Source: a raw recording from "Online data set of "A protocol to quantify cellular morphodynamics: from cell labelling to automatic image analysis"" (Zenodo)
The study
The authors give a step-by-step protocol, from culturing and labelling cells to segmentation and tracking in the free Icy software, for measuring cell shape and movement in live fluorescence recordings.

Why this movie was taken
It is one of two example time-lapses supplied for practising the analysis, not a test of a hypothesis. It shows live amoeboid cells, inferred to be Entamoeba histolytica trophozoites; the file does not name the organism. No treatment or stimulus is recorded; strain, medium, substrate and temperature are unknown. Greyscale shows one fluorescence channel, named 561 (taken as 561 nm excitation). The label is not recorded; a whole-cell dye such as CellTracker Red and spinning-disk confocal imaging are inferred. What the bright spots are is not stated. Single panel, single focal plane, 25x objective, 0.482 µm per pixel, field 247 µm wide. 73 frames, about 1.04 s apart, 0 to 74.7 s. All frames are kept, lightly smoothed, with one fixed contrast (gamma 0.7) and no registration or bleach correction; the brightest spots are saturated. Parts of cells above or below the plane are not captured, so outlines and brightness may also change with focus.
Question the movie can be used to answer: how do the shape, position and motility of individual cells vary over about 75 s, and do cells differ from one another?

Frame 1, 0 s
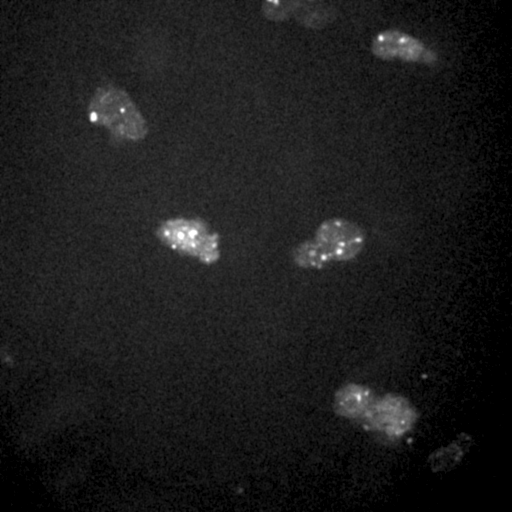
These cells are probably Entamoeba histolytica trophozoites, the motile, feeding stage of a gut parasite. In other work on this species, a cortex of actin and myosin II squeezes the cytoplasm until the membrane lifts locally off the cortex. Fluid cytoplasm then fills the resulting bleb, a new cortex assembles beneath it, and contraction at the rear, the uroid, brings the body along (PMC9337749; PMC11302856). A cell can therefore reshape within seconds, and the recording asks how shape and displacement vary among cells over 75 s.

About seven cells lie scattered, most without neighbours, and the well-captured single ones are roughly 31–37 µm long, as expected for trophozoites. Several already look polarised or constricted: the cell near the top right tapers to a dim tail, and the central right cell joins a rounded lobe to a smaller, granular one, as if cytoplasm were passing through a neck. The larger two-lobed body at lower right could be one constricted cell or two touching cells. Label fills the cytoplasm unevenly and concentrates in puncta, probably endosomes or other vesicles that took up dye, and cells differ in load. The faintest cells may be poorly labelled or mostly out of plane. One frame cannot show which ends lead.

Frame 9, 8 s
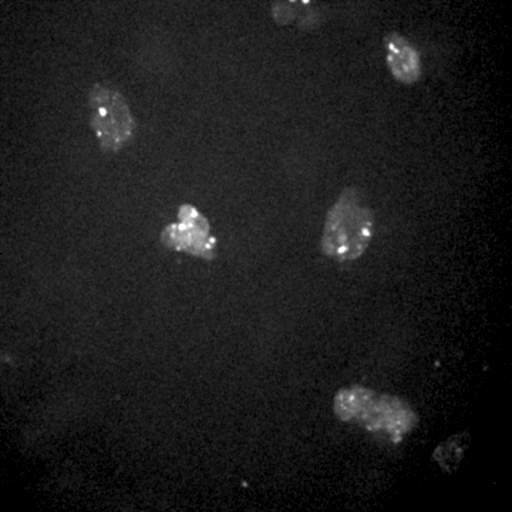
The cells reshape mostly in place, redirecting their protrusions within seconds, as expected for pressure-driven blebbing. In the central right cell, the small granular lobe empties into the body by about 3 s, supporting the idea of cytoplasm passing through a neck and suggesting that lobe was the contracting rear. The body then pushes a tapered protrusion up and to the right, but by 7 s this has been absorbed and a second grows upward. This newest lobe is dim and almost free of puncta, as if fluid cytoplasm enters before the granules; being thin or partly out of plane could also make it dim.

The top right cell rounds up as its dim tail fades by about 5 s; a new lobe then opens beside the old tail and fills downward within 2 s, leaving the brightest puncta at the opposite end. The upper left cell pushes out a small bud at its lower margin by 2 s, and granules drift into it. The central left cell raises a rounded bud that puncta enter, with little net travel. The two-lobed body barely changes, so activity differs among cells, and one-or-two cells remains unresolved.

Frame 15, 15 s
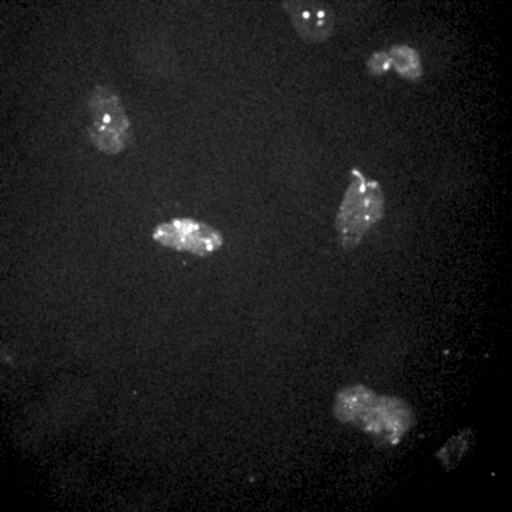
Pressure-driven flow now carries granules as well as fluid cytoplasm, and in the central right cell it shifts the body by roughly 10 µm. Its dim lobe widens up and to the right by 9 s, then at 10 s the brightest punctum becomes a curved streak about 18 µm long. It is compact again inside the lobe at 11 s, so the streak is motion during one exposure rather than a tubule: streaming on the order of 20 µm/s. This supports fluid entering first and granules following, while the rear narrows, probably contracting. After a pause of about 2 s, a punctum streaks beyond the cell's upper margin at 15 s, probably into a bleb just opening.

The top right cell swells a lobe sideways between 12 and 15 s, with a bright punctum at the neck. The cell at the top edge advances into view, its puncta following a dim, rounded front. The central left cell absorbs its bud and lengthens instead. The upper left cell and two-lobed body hardly change.

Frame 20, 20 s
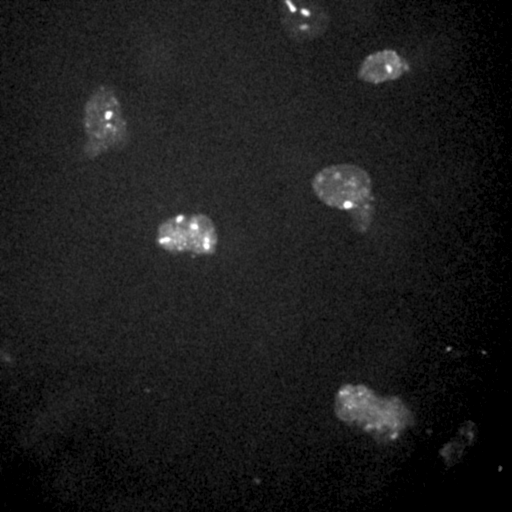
Two cells now relocate by emptying themselves into a new bleb. In the central right cell, the punctum that streaked out at 15 s was indeed entering an opening bleb: a dim, rounded lobe surrounds it at 16 s, outgrows the old body by 18 s, and leaves only a narrow, dim tail by 20 s. Most of the cell thus passes up and to the left in about 4 s, carrying the body roughly 10 µm. The shrinking rear suggests uroid contraction driving flow through the neck. The brightest punctum enters early, then settles by the neck, so granules do not always lag the fluid; nearness to the opening probably matters.

The top right cell does the same on a smaller scale, its left lobe taking up the contents while the right shrinks to a nub. The upper left cell puts out a dim, punctum-poor lobe at its lower end. The central left cell shortens and thickens, and puncta in the top-edge cell stream away from its former front, suggesting reversal. The two-lobed body keeps its outline, but from about 18 s its upper left lobe brightens while the other begins to dim.

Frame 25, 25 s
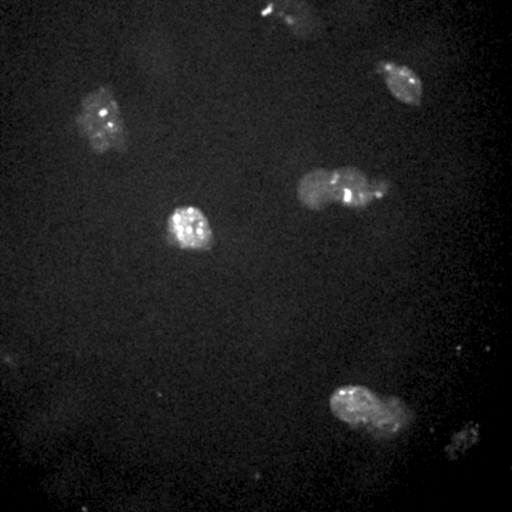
The central right cell starts another bleb before its old rear has fully emptied. Its tail shrinks until, by 23 s, a small dim bud opens on the left, roughly opposite. That bud swells within about 2 s into a lobe nearly 18 µm across, still free of puncta, while puncta at the neck stretch out, suggesting that granules are just beginning to flow. A second, smaller bud opens beside the old tail at the same time and takes in a punctum by 24 s, but it stays small while the left one grows. Uroid contraction probably supplies the pressure. In other work on this species, inflating one bleb lowers the chance of others across the whole cell (PMC9337749), which could explain why only one of the pair wins. Successive main blebs on one side preserve some direction.

The top right cell instead reverses: a lobe opens beside the nub left at 20 s, a bright punctum enters at 23 s, and the former front tapers into a tail, shifting the body about 11 µm. The old rear can therefore become the new front within seconds.

The central left cell retracts its left side and rounds up, crowding its puncta. In the two-lobed body the upper left lobe smooths and gains brightness, while the other loses a similar amount and their sum stays nearly constant. This supports flow within one cell, though two overlapping cells or a tilt through the focal plane remain possible.

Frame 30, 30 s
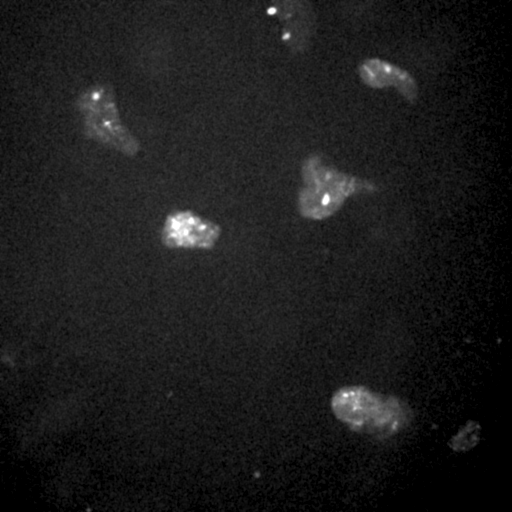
The amoebae keep repeating a fill, pause and rupture cycle. In the central right cell, flow reaches the left lobe by 26 s, when the brightest punctum streaks about 12 µm through the neck. The cell then holds a pear shape with a narrow granular tail for about 2 s, until a dim, punctum-poor lobe opens on its upper side within one frame, at 30 s. The tail shrinks and its end punctum disappears from view in that same second, so uroid contraction probably pushed out the new bleb, at a steep angle to the last. This weakens the idea that successive blebs preserve direction.

The top right cell reverses again: its tapered rear opens into a bud at 28 s, a punctum streaks in at 29 s, and the opposite end narrows. The central left cell fills a lobe on its right with granules, while the upper left cell lengthens more slowly over 4 s. The top-edge cell extends inward again, so its suspected reversal was brief at most. The two-lobed body hardly changes.

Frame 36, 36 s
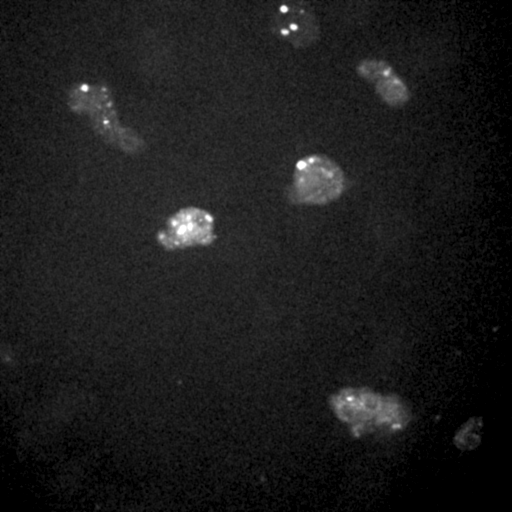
The central right cell completes another fill and then pauses, resetting its shape before a new bleb opens. At 31 s its brightest punctum streaks about 19 µm from the left lobe into the upper one, matching the earlier streaming speed. That left lobe empties within about another second, so a recent front can become the donor. The punctum then stays at the upper margin, probably stopped by the re-formed cortex, while the cell rounds and its tail shrinks. At 36 s a dim bud opens at the lower left, away from the filled lobe, further evidence against persistent direction.

The top right cell tapers at both ends until its former rear reopens at 35 s, another reversal. By 36 s two lobes share a neck. The central left cell raises a granule-filled dome in place. In the top-edge cell, a punctum streams in from beyond the field by 34 s without advancing the front, so internal flow need not mean locomotion. The upper left cell narrows at its middle. The two-lobed body pushes out a small bud from its lower margin, and part of the brightness its upper left lobe had gained returns to the other, as if contents were sloshing back; a change of tilt could look the same.

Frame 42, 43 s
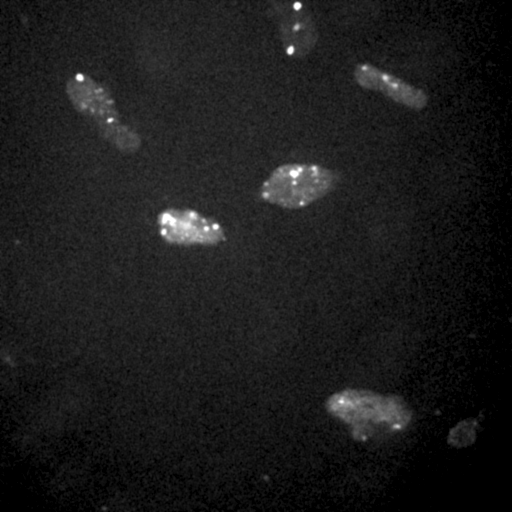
The central right cell shows that a bleb can carry its contents across without first narrowing to a tight neck. The lower left bud swells into a broad lobe by 38 s, and the old body passes into it through a wide opening. The brightest punctum travels only a short way with the notch between lobes, without the long streaks seen earlier, as expected if a wider passage slows the flow. By 40 s the cell is lens-shaped and about 10 µm further left. It then holds that form to 43 s with puncta at its margin, probably while the cortex reassembles and pressure rebuilds.

The top right cell becomes active at both ends in turn. Its lower end advances at about 2 µm/s until 40 s, while the upper left lobe drains to a dim taper and draws in about 7 µm, so the length stays near 29 µm. The tapered end then refills from 40 s, taking in granules and re-extending about 7 µm, just as the lower end stops. The stretch to about 37 µm by 43 s therefore comes mostly from the old rear reopening, not from the front running on. In the top-edge cell, a punctum streaks to the front at 38–39 s as that margin advances about 5 µm, so here flow does accompany extension. The central left cell flattens its dome and lengthens in place. The upper left cell keeps its waist as its upper end pushes out a few micrometres at 40 s, and the two-lobed body enlarges a small lower lobe.

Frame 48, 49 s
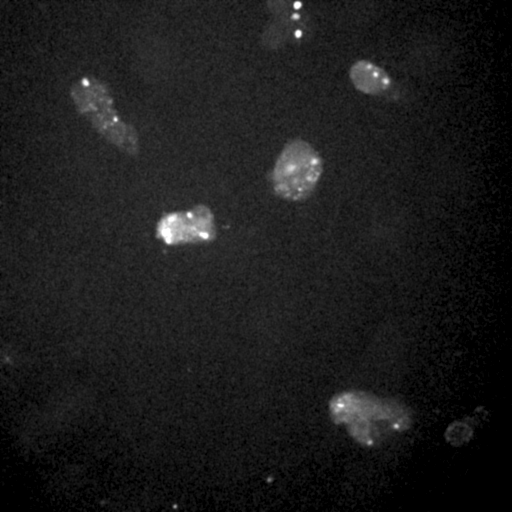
The central right cell ends its roughly 4 s pause by bursting through its upper margin, where its brightest puncta had been waiting. At 45 s they streak out into a barely visible bleb, and by 46 s that side has advanced about 12 µm. The opening was probably wide, because the old body merges into the lobe by 47 s without leaving a tail, and the cell is egg-shaped by 49 s. Puncta beside the opening again travel with the first fluid.

The top right cell completes the reversal begun when its upper left end refilled: its former leading end thins to a dim tail by 47 s while the refilled end rounds up, advancing only a few micrometres. The old front has probably become the contracting rear, so extension gave little lasting travel.

The central left cell draws in its right tip and raises a dim bud above it. In the top-edge cell, a punctum-poor lobe opens sideways as its leading punctum falls back about 9 µm. The upper left cell's waist fills, and the two-lobed body lengthens its lower lobe slowly.

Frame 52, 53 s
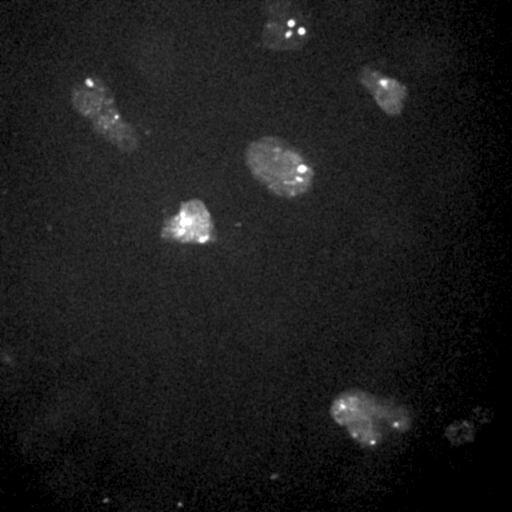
The central right cell blebs again after a pause of only 2–3 s, shorter than the one before. The dim bud at its left margin broadens from 50 s, swells into a punctum-poor lobe by 52 s, and by 53 s has merged with the body into one ellipse, its front about 13 µm further on. The brightest puncta gather on the opposite side while dim cytoplasm moves forward, supporting the idea that granules far from an opening lag behind the fluid. Their positions suggest a rear, but no narrow uroid is visible.

The top right cell refills its dim tail from 50 s, passing its contents through a neck until the other end becomes the tail at 53 s. Any switch of that tail to a contracting rear was therefore brief, or it was already reopening at 49 s.

The central left cell draws granules from its left side toward its growing upper lobe, leaving a dim corner, probably contracted, with little travel. Puncta enter the top-edge cell's visible part with little frontal advance, while the upper left cell and two-lobed body change little.

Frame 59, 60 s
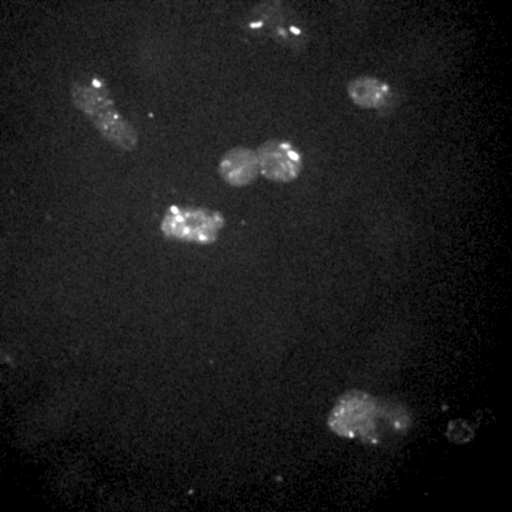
The central right cell pauses for about 4 s, then blebs again on the same side as its last advance. At 54 s its short streaks become discrete puncta, so internal flow has slowed, and the body shortens slightly as pressure probably rebuilds. A dim bud appears on the left by 58 s and becomes a lobe about 19 µm across by 60 s, joined to the body by a constriction. Elongated granules in the lobe suggest fast entry through that neck, while the brightest puncta remain on the far side. Two successive blebs here share a direction, so persistence is possible but not consistent.

The top right cell reverses yet again: a lobe fills beside its upper left tail at 55–56 s, leaving a dim patch at the former front and shifting the body about 7 µm. In the top-edge cell, a punctum streams sideways at 57–60 s, probably into a lobe too dim to outline clearly. The central left cell collapses its dome and spreads right in place, and a dim, rounded zone now shows inside it, perhaps a vacuole or the nucleus. The upper left cell smooths out its waist, and the two-lobed body draws in its lower lobe.

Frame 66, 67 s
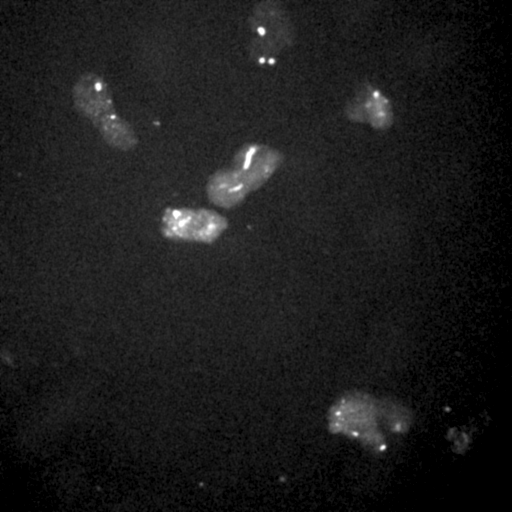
The central right cell fills its left lobe, pauses for only about 2 s, then blebs again at the lower left, a third successive bleb towards roughly the same side. Its brightest punctum reaches the neck at 61 s and is through by 62 s, leaving the donor lobe as a blunt tail. At 66 s a bud opens beside marginal puncta and is about 20 µm across by 67 s. Nearby puncta streak in early, while the brightest one, farther away, makes a 10 µm streak a second later, supporting the importance of nearness to the opening.

The top right cell's dim patch at the former front was probably already reopening at 60 s: it swells, takes in granules by 62 s and becomes the main body, and a dim lobe then spreads left at 67 s. In the top-edge cell, two puncta stream some 16–19 µm inward, now stopping at its front. The upper left cell's waist returns, and the two-lobed body re-extends its lower lobe about 5 µm. The central left cell stays in place, its dim inner zone still visible.

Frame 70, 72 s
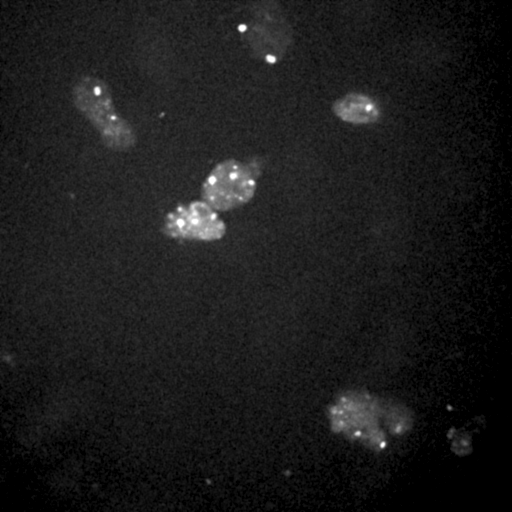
The central right cell completes its lower left bleb: by 68 s its brightest punctum has crossed about 17 µm to the far margin, and by 70 s the old body is a narrow, dim tail. Flow then stops; puncta become compact, the body rounds and the tail shrinks, as expected while the cortex reassembles and the uroid contracts.

This advance brings it against the central left cell at 70 s. A bud about 10 µm wide rises at the contact, with a bright rim and dim centre by 72 s. The dim zone seen inside the central left cell for the previous 10 s shifts to that edge and becomes the bud's centre, so the bud most likely belongs to this cell and holds a vacuole or the nucleus. One plane cannot fully exclude a piece of its neighbour, nor show that contact triggered it.

The top right cell fills its left lobe and merges into a compact ellipse, shifted about 6 µm, its brightest punctum lagging at the rear. In the top-edge cell, a punctum streaks sideways past the visible margin at 70–71 s, probably into a faint bleb. The upper left cell and two-lobed body barely change.

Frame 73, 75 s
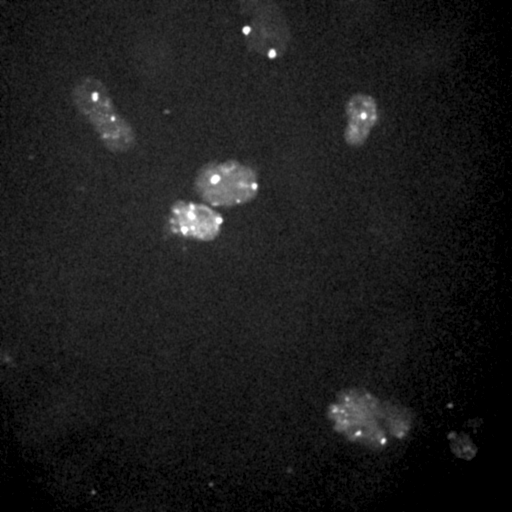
The two most active amoebae are still launching blebs as the recording ends. The central right cell absorbs its tail during a pause of roughly 4 s. At 75 s a broad, dim, punctum-free margin opens about 4 µm to the left, while another punctum trails a short streak, so flow has resumed. The brightest punctum, although beside the opening, has not yet entered, so nearness alone does not ensure early entry.

The top right cell draws in its left side and buds downward at 73 s. The lobe advances about 10 µm by 75 s and brightens as contents enter through a neck, again a sharp turn.

The central left cell shortens and takes its bud back into the body, which supports the bud being its own; a curved bright rim remains inside, perhaps around a vacuole. Contact leads to no visible fusion or uptake.

The other cells hardly change. Cells thus differ markedly over 75 s: some reshape and relocate repeatedly, some reshape in place, and others stay comparatively quiet.

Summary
The cells, probably *Entamoeba histolytica* trophozoites, appear to move by pressure-driven blebbing. Cytoplasm bursts into a new lobe, the old body drains through a neck and often becomes a shrinking tail, and after a pause of a few seconds another lobe opens. Actomyosin contraction and cortex reassembly, known from other work, probably drive this cycle but were not labelled. In that work, inflating one bleb lowers the chance of others across the cell (PMC9337749), which would fit the pauses and the single winner when two buds opened at 23 s.

The central right cell showed the cycle best: it emptied into a new lobe at 15–20 s, was lens-shaped at 40–43 s, bilobed at 60 s, and was opening another bleb at 75 s. Its puncta streaked at up to about 20 µm/s, much faster than the body moved. The top right cell often swapped front and rear; it reached about 38 µm at 43 s because its old rear refilled as its front stopped. The central left cell reshaped almost in place and touched its neighbour from 70 s, without visible fusion or uptake. The upper left cell lengthened slowly and later shortened in part, while the two-lobed body shifted brightness between its lobes and reworked its lower margin.

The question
The movie answers this partly: it clearly shows differences between cells, but gives only approximate values. Comparing 0 and 75 s, the central right cell moved about 58 µm net and the top right cell about 40 µm. The top right cell's centre covered about 110 µm of path for that gain, so reversals wasted much of its movement. The central left and upper left cells and the two-lobed body moved only about 6 µm. Shape change and travel separate: the upper left cell stretched from roughly 33 to 48 µm by 42 s, then shortened to about 41 µm, with little displacement. The frames at 20, 43 and 60 s show the varied shapes.

The top-edge cell is cut off, the faint cell beside the two-lobed body is too dim to outline well although it shifted about 12 µm by 33 s, and the two-lobed body may be two cells. One focal plane, few cells and 75 s cannot show whether these are lasting cell types or passing states.

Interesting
1. Puncta near an opening often enter a bleb early (15, 45, 67 s), while distant ones lag (53 s); at 75 s a nearby one did not. Flow, tethering or size may sort organelles. The streaming is clear, the sorting rule uncertain. Fast volumetric imaging with identified endosomes and tracer beads could test it.

2. The central right cell's successive main blebs turned by roughly 30–110°, sharply at 30, 36 and 45 s, yet from 8 s onward all nine opened within about 80° of its net path, and three at 53–67 s pointed roughly one way. Weak directional memory may lie in the cortex or uroid. Confidence is low, because the net path is itself the sum of so few blebs; many long tracks with labelled actin and myosin II, compared with randomised bleb directions, would test it.

3. In the two-lobed body, between about 15 and 25 s one lobe gained about 70% in brightness as the other lost over 40%, with the sum nearly constant; part returned by 36–39 s. This fits cytoplasm shared within one cell, although a tilt through the focal plane could mimic it. A dim zone later lay between the lobes, so an adhering pair, a stalled division or a large vacuole remain possible. Membrane and nuclear labels, z-stacks and photobleaching one lobe would show whether cytoplasm is shared.

